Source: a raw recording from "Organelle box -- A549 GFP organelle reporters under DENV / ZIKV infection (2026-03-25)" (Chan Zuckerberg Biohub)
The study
Live A549 human lung adenocarcinoma cells, each well carrying one GFP-tagged organelle marker, are imaged every 6 h on a spinning-disk confocal with dengue virus, Zika virus or no virus (two uninfected wells).

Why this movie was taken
It is one of 9 fields from the dengue well (C4) with this marker, part of a systematic collection for comparing organelles and cell shape across conditions; it was not picked for any event. Left: GFP-tagged SLC3A2, a plasma membrane marker, as a maximum projection that may not span the whole cell depth (gamma 0.7; brightest parts can saturate). Right: label-free phase reconstructed from brightfield, one plane. Scale 0.353 µm per pixel. Only 4 frames, at 0, 6, 12 and 18 h after the first; filming began a few hours after virus was added, exact delay and dose not given. No channel reports which cells are infected. Cells can move, divide or detach unseen between frames. Bleaching, drift and focus are uncorrected. Fields of one well may overlap and are not independent replicates.

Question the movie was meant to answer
Over 18 h in the dengue-treated well, do the plasma membrane marker, cell shape, cell number or phase texture change, in which cells, and how does this compare with uninfected and Zika fields?

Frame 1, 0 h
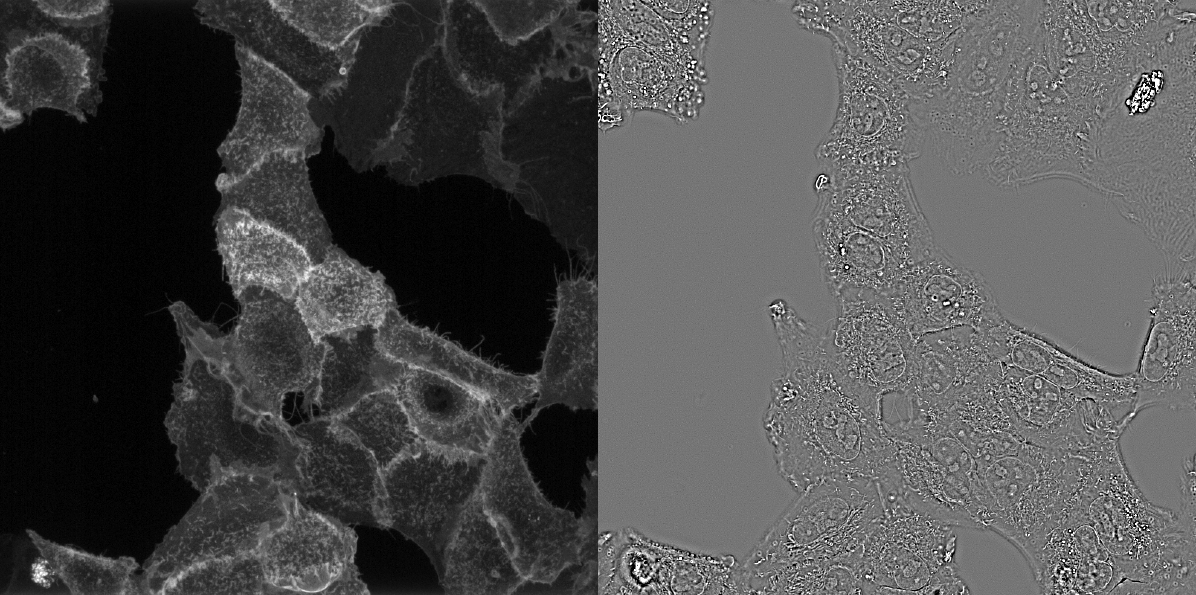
These A549 lung epithelial cells form a subconfluent sheet, with neighbours in contact and free edges facing bare substrate. GFP-SLC3A2 marks their surface: SLC3A2 (CD98hc) is known to carry amino acid transporters such as LAT1 to the plasma membrane and to associate with β1 integrins, linking nutrient uptake to adhesion. Dengue normally enters by endocytosis, replicates on ER membranes, buds into the ER and leaves by secretion, so any surface change would probably be indirect, through trafficking, stress, adhesion or death.

Now the cells look mostly healthy and spread. SLC3A2 picks out short streaks across their upper surfaces, probably microvilli and small folds, plus fine filopodia or retraction fibres at free edges and around a small gap. Contacts are bright, likely because adjoining or overlapping membranes stack in projection. SLC3A2 signal differs severalfold between neighbours, from two bright compact cells to broad, dim, flat ones; expression, height or folding could explain this. The dark centre in one cell may be its top lying outside the projection. Phase shows intact nuclei with nucleoli and granular cytoplasm. One lower-edge cell holds a bright SLC3A2 clump over a dense phase body, perhaps engulfed debris or early death. Nothing identifies infected cells, and this uneven state is the baseline.

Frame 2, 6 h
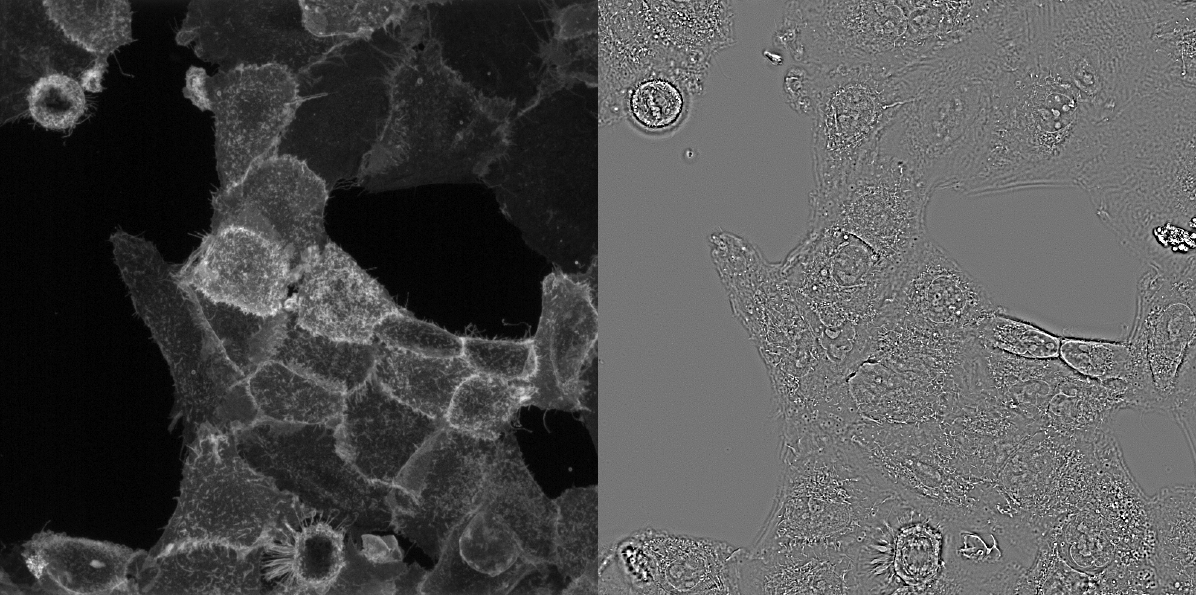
The sheet is dividing and spreading, with no widespread rounding or loss of surface SLC3A2. Two cells have rounded up in different stages of mitosis. The upper one holds a dense central bar in phase, like a metaphase plate seen edge-on. The lower one holds two parallel bars about 9 µm apart on either side of a clear zone, as expected once sister chromatids have separated in anaphase. It stays tethered by radiating retraction fibres; in other cells integrin adhesions anchor these fibres while the body rounds [PMC10104879]. Their hollow SLC3A2 rings probably mean the projection misses the cell tops. Where one elongated outline bordered the large gap, two small, similar cells now abut with a sharp SLC3A2 boundary. Two nuclear outlines already lay in that strip at 0 h, so they may have been daughters finishing separation, or overlapping neighbours, rather than products of a whole division in this interval.

Neighbours have closed the small gap inside the sheet, and a cell at the free edge has extended a broad protrusion onto bare substrate; covered area rises from about 63% to 72% of the field. The two bright compact cells remain bright, so their high SLC3A2 signal lasts at least 6 h. The dense body in the lower-edge cell persists while that cell stays spread, favouring engulfed debris over early death. Nothing here is specific to dengue; infected cells could look like this too.

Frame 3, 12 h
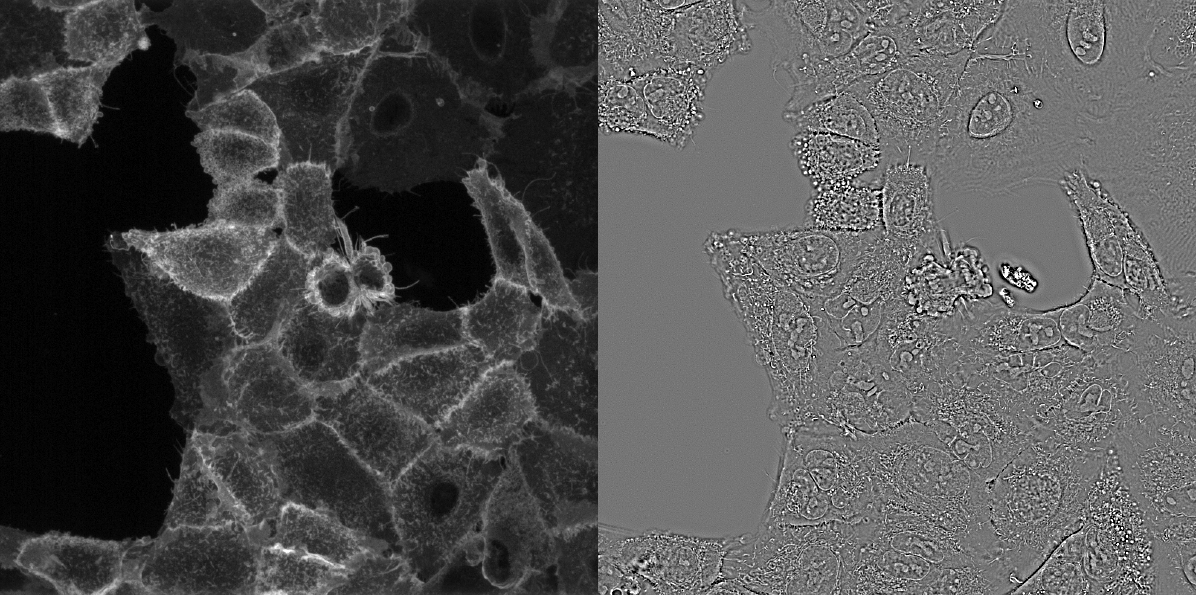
The sheet keeps proliferating and packing more tightly, with cells now covering about 78% of the field. Where the two rounded cells stood at 6 h, pairs of spread cells now abut, supporting completed mitosis followed by respreading; the lower pair meets across the line expected from the earlier separated plates. Paired small cells along the free edge, and two slender cells replacing one beside the large gap, are probably also daughters; their divisions went unseen.

At the large gap, a new rounded doublet joins at a narrow waist, with blebs around its margins and retraction fibres still anchored. This fits late cytokinesis, when blebs at the poles are normal in other cells [PMC8065111], but apoptotic blebbing is not excluded. Its parent may be one of the two bright compact cells; the likely other has become wedge-shaped, so a bright cell need not stay compact.

Two broad, dim cells now have sharply rimmed oval nuclei beneath dark SLC3A2 ovals, so these cells have probably thickened over the nucleus, lifting the top membrane out of the projection. Nucleoli remain visible, so they are not in mitosis.

Cells have filled the smaller gap. SLC3A2 still outlines contacts and microvillus-like streaks. Some cells, mainly compact ones, look more granular in phase, perhaps from vesicles, lipid droplets or thickness. The lower-edge SLC3A2 clump is gone, but a smaller dense residue remains in phase while that cell stays spread, fitting engulfed material being broken down. Infection cannot be assigned.

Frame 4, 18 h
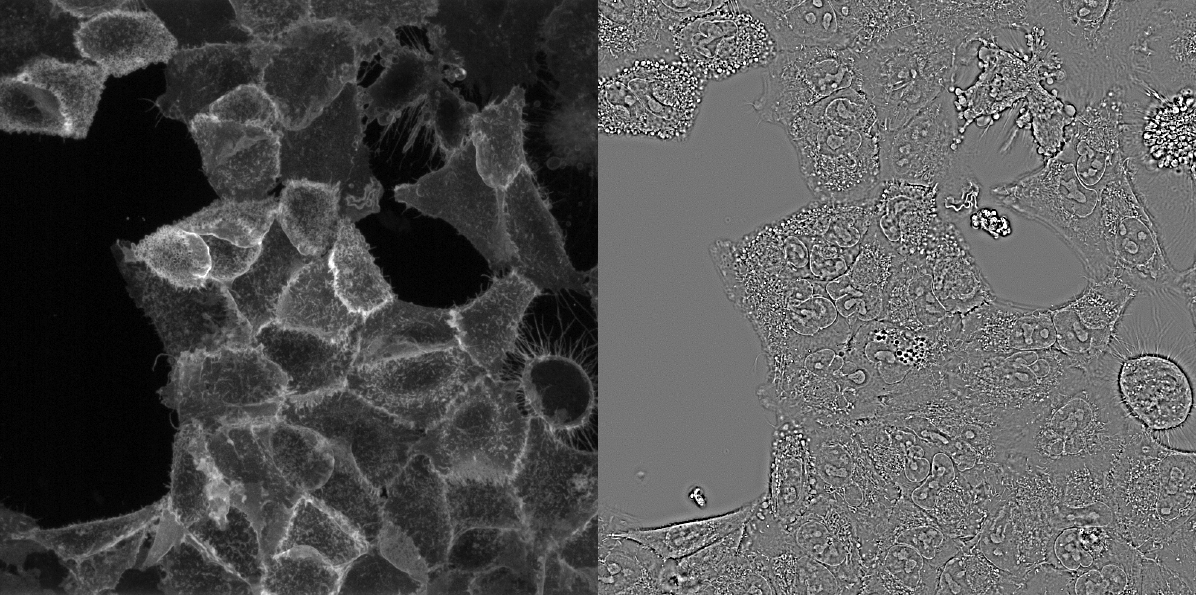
The sheet is more crowded, but cells claim little new substrate: covered area stays near 79% of the field. Loss of spreading among the broad, dim cells offsets advance elsewhere. The 12 h doublet has given way to two adjoining, well-spread cells, favouring cytokinesis over apoptosis. The bright wedge-shaped cell has been replaced by smaller overlapping cells, probably daughters, and the slender pair beside the large gap has spread out.

On the side of broad, dim cells, one large cell has rounded to about 27 µm behind a crown of retraction fibres. No nuclear outline shows in it, so it is probably in mitosis, and it is much wider than the rounded cells at 6 h. Higher up, where a broad cell had a raised nucleus at 12 h, a knobbly two-lobed body stands on long fibres over newly bared substrate, as in blebbing cytokinesis, a collapsing cell or two contracting neighbours. Near it, a round, coarsely beaded body with little SLC3A2 looks more like death, but its fate is unseen.

One interior cell now holds a cluster of round vesicles that look dark in phase where nucleoli look bright, which favours fluid-filled vacuoles over dense lipid droplets, although focus can invert contrast. A smaller refractile cluster indents a nucleus in another cell. Most cells retain surface SLC3A2, so there is no sheet-wide cytopathic change. Texture is coarser than at 12 h, a change the uninfected fields examined do not share, but infected cells are unmarked and dengue cannot be assigned as the cause.

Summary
These A549 cells form an adherent, proliferating epithelial sheet. SLC3A2 (CD98hc), known to support amino acid transport and integrin signalling, marks their contacts, probable microvilli and retraction fibres. At 0 h the sheet is subconfluent, and its cells differ severalfold in SLC3A2 signal.

By 6 h a small internal gap has closed, a cell has spread onto bare substrate, and two cells have rounded, one with a metaphase-like bar and one with two separated, anaphase-like plates. By 12 h pairs of spread cells occupy both sites, which supports completed division, and a blebbing doublet stands beside the large gap. By 18 h spread cells have replaced it, favouring cytokinesis over death. The sheet is now more crowded, with smaller, overlapping cells.

Among the broad, dim cells, two show raised, sharply rimmed nuclei at 12 h. At 18 h one large cell in that region has rounded, a knobbly body stands on retraction fibres and a beaded body may be dying. Most cells stay attached with SLC3A2 at their surface, so growth outweighs visible loss.

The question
This movie answers the question partly. Nuclear outlines rise by eye from roughly 30 to 50, although cells also move in and out of the field; covered area rises from 63 to 72, 78 and 79%. Shape changes are mostly rounding and respreading of individual cells (6 and 12 h), plus collapse or rounding among broad, dim cells (18 h).

Five other fields allow a limited comparison: one more dengue, one Zika and three uninfected from two wells. SLC3A2 per covered area rises 15% here, 7% in the other dengue field, 22% with Zika and 6 to 23% without virus, so the marker gives no sign of a dengue effect. Division, retraction fibres, blebbing doublets and broad, dim cells also occur without virus. Between 12 and 18 h coverage gains 7 to 10 points in the uninfected fields but at most 2 in the dengue fields; the Zika field is already full.

Phase texture separates the fields best. Its typical contrast rises about 12% from 12 to 18 h in both dengue fields and 13% with Zika, but changes by only -8 to +2% without virus. Strongly refractile material grows from 1.9 to 4.5% of cell area here, from 1.4 to 7.5% in the other dengue field and from 0.9 to 5.8% with Zika, but stays at 0.6 to 1.5% at 18 h without virus. Late rounding, vesicles and damaged cells therefore fit a virus-associated change. With one well per virus, few fields, differing density and possible focus shifts, this is suggestive only, and no cell can be called infected.

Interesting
1. Several nuclei look lobed or kidney-shaped at 12 and especially 18 h, whereas most were oval at 0 h. In other cells, mature Zika replication compartments press the nucleus into a bean shape, and dengue builds similar compartments [PMC8699624]. However, lobed nuclei also occur in an uninfected field at 18 h, so crowding, recent division or A549 variability may suffice. Confidence is low. Test with a DNA dye, lamin and dengue NS3 or dsRNA staining, scored blind against uninfected wells.

2. One interior cell holds clustered vesicles at 18 h, dark in phase, and another has a smaller refractile cluster. They could be vacuoles, swollen endolysosomes or engulfed remains; lipid droplets seem less likely. The other dengue field has a larger cluster from 6 h and heavily vacuolated cells at 18 h; an uninfected field shows only a small one. I am confident in the clusters, not their identity or cause. Test with BODIPY, LAMP1 and dextran uptake, together with viral antigen.

3. Broad, flat cells have the dimmest SLC3A2, and the 18 h rounding and collapse fall in their region. They might be polyploid or senescent-like, or low expressers of the tag; thinness alone could dim them. The rounded one is about 27 µm across, against roughly 16 to 22 µm for the 6 h mitotic cells, which fits a larger cell. Uninfected broad cells can also show raised nuclei without collapsing. The pattern is fairly clear, its cause is not. Test with volume-corrected SLC3A2, DNA content, senescence markers and minute-scale tracking with a death dye.

